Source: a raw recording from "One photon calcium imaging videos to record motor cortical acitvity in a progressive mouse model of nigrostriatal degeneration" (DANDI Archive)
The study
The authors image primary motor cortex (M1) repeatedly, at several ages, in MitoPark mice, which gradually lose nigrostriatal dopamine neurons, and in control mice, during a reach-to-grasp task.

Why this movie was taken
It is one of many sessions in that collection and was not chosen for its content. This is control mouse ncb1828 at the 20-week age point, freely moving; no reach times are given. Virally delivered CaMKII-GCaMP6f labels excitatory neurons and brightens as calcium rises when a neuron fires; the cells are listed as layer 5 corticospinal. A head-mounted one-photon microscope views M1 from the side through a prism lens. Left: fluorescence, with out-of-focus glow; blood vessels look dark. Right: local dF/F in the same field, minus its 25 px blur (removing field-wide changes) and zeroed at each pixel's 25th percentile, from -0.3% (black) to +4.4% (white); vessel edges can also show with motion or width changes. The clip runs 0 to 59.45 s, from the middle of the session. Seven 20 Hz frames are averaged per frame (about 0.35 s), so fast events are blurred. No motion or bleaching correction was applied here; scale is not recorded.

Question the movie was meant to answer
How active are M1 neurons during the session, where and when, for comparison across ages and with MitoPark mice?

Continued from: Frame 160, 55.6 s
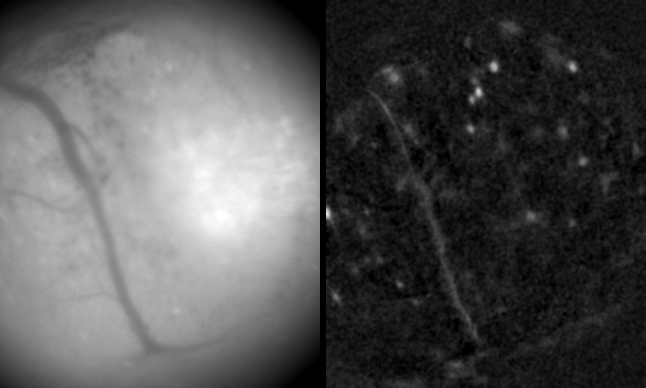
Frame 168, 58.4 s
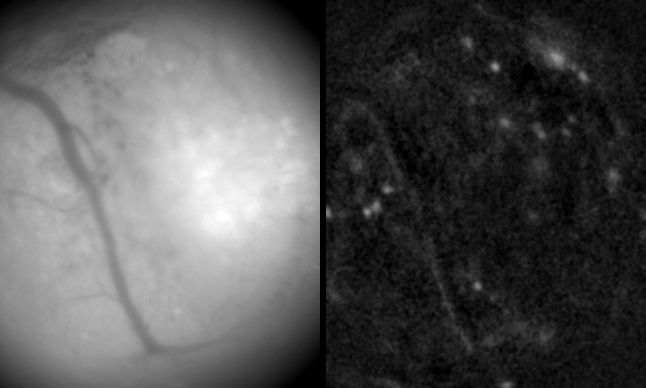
Corticospinal firing thins out in the upper cluster, then rebuilds across the vessel. The two adjacent upper neurons that had traded the lead dim together after 55.6 s and are weak by 57.0 s, while the cell just above them brightens slightly again at 56.7 s, then declines only slowly and is still active at 58.4 s, probably because it keeps spiking.

Across the vessel, one neuron by the wall and another farther away are active at 56.7 to 57.0 s. By 57.4 s, three close neighbours replace them and hold their signal for about a second. They lie at the sites of the leader and the adjacent cluster that fired together around 32 s, so a small group seems to be reactivated, which fits a recurring shared input. The vessel signal is almost gone when these three appear, and the upper cell stays in place, so motion is an unlikely cause.

By 58.4 s, several upper and outer neurons and one beside the lower vessel join. Paired vessel edges have returned by then, so the broad outer signal is less certain. The doubtful spot at the vessel's upper end fades as the vessel signal weakens, favouring a motion or vascular origin.

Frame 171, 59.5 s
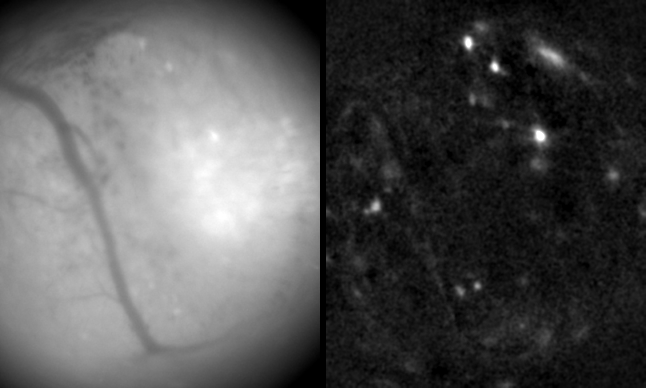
Excitatory drive appears to concentrate on three upper corticospinal neurons as the clip ends. All are modestly active at 58.4 s. The two uppermost rise together and are very bright by 59.1 s, suggesting shared input. The third, nearer the central glow, keeps climbing to 59.5 s and stands out in the unsubtracted fluorescence, so its burst is probably still building. One of the upper two gains a short process as its soma brightens, probably a dendrite, while a weaker cell below joins at 59.1 s.

Across the vessel, the previous trio splits: two members fade, but one dips and then brightens again at 59.5 s, fitting renewed spiking. Beside the lower vessel, one neuron peaks near 59.1 s and dims as a neighbour appears.

The broad outer signal, doubtful at 58.4 s, persists as the vessel edges weaken, favouring out-of-focus neurons or dendrites over motion. Across this minute, M1 activity stays sparse, with changing local ensembles; without reach times, their link to movement remains open.

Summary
Layer 5 corticospinal neurons in M1 integrate cortical and thalamic input and send their output to the spinal cord. Spiking lets calcium in, GCaMP6f brightens, and the signal falls as calcium is cleared, here usually to half within about a second. In this control mouse, firing stayed sparse while membership kept changing: about eight sites were bright at a time (range 1 to 18), yet over 100 lit up at least once. One field-edge neuron led the first seconds, and roughly a dozen cells were active by 5.6 s. After a lull near 11 s a second wave peaked around 13.5 s. One neuron across the vessel dominated from 15 to 17 s, before three upper cells and about ten weaker ones rose almost together at 17.8 s. Activity narrowed to a small upper group around 25.2 s, spread out by 30.4 s, almost stopped at 35 to 37 s, and later centred on a cluster across the vessel. It was most widespread at 45.1 to 45.5 s. Upper cells led again from 48.3 s and at the end. The number of bright cells varied slightly more than independent firing would give, so some drive is probably shared, but most of the turnover needs none. Tissue shifts stayed below about 0.6 pixel and did not track the number of bright cells.

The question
The movie answers it partly. It shows where and when: cells on both sides of the vessel take part, and active sites are about as dense in the central glow as in the tissue around it, so the glow marks indicator and scattered light more than extra firing. How active is less clear. dF/F is not a spike rate, dividing by scattered light shrinks responses, the display saturates at 4.4% while the strongest cells reach about 8%, averaging blurs fast events, and weak or deep cells may be missed. The unsubtracted fluorescence also rises and falls by about 1% across the whole field, unrelated to the number of bright cells; it could be neuropil calcium, blood volume or movement. Measured the same way, one minute from this mouse at 16 weeks averaged about 11 bright sites and one from another 20-week control about 25, so a single minute cannot show effects of age or dopamine loss. Without reach times nothing can be tied to movement.

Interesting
1. Close neighbours often hand over activity (9.8, 33.9, 55.3 s), which looks like shared input or local inhibition. But it happened no more often than when each cell's trace was shifted randomly in time, here and in the two other control minutes. Only sites less than about 14 pixels apart were clearly more correlated than that, and optical overlap could contribute. Coincidence is the simplest reading. Test: motion-corrected, demixed traces across the full session, then silencing local interneurons if an excess remains.

2. Some neurons stay active for many seconds, one from about 38 to 48 s through at least four separate rises, another near 8% for over a second around 16 s and near 7% again around 46 s. Signals that rise again before decaying point to repeated bursting rather than slow calcium clearance. Test: electrophysiology combined with imaging, and alignment to posture and reach video.

3. Two neurons across the vessel, about 22 pixels apart, were active together five times (near 5.6, 12.5, 32.5, 48 and 57.7 s), each also firing alone. Their correlation, 0.74, exceeded every time-shifted comparison. This could be a recurring pair within an ensemble, but confidence is moderate: it was picked from several thousand pairs in one minute. Test: check whether the pair recurs in the rest of the session and around the same behaviour.

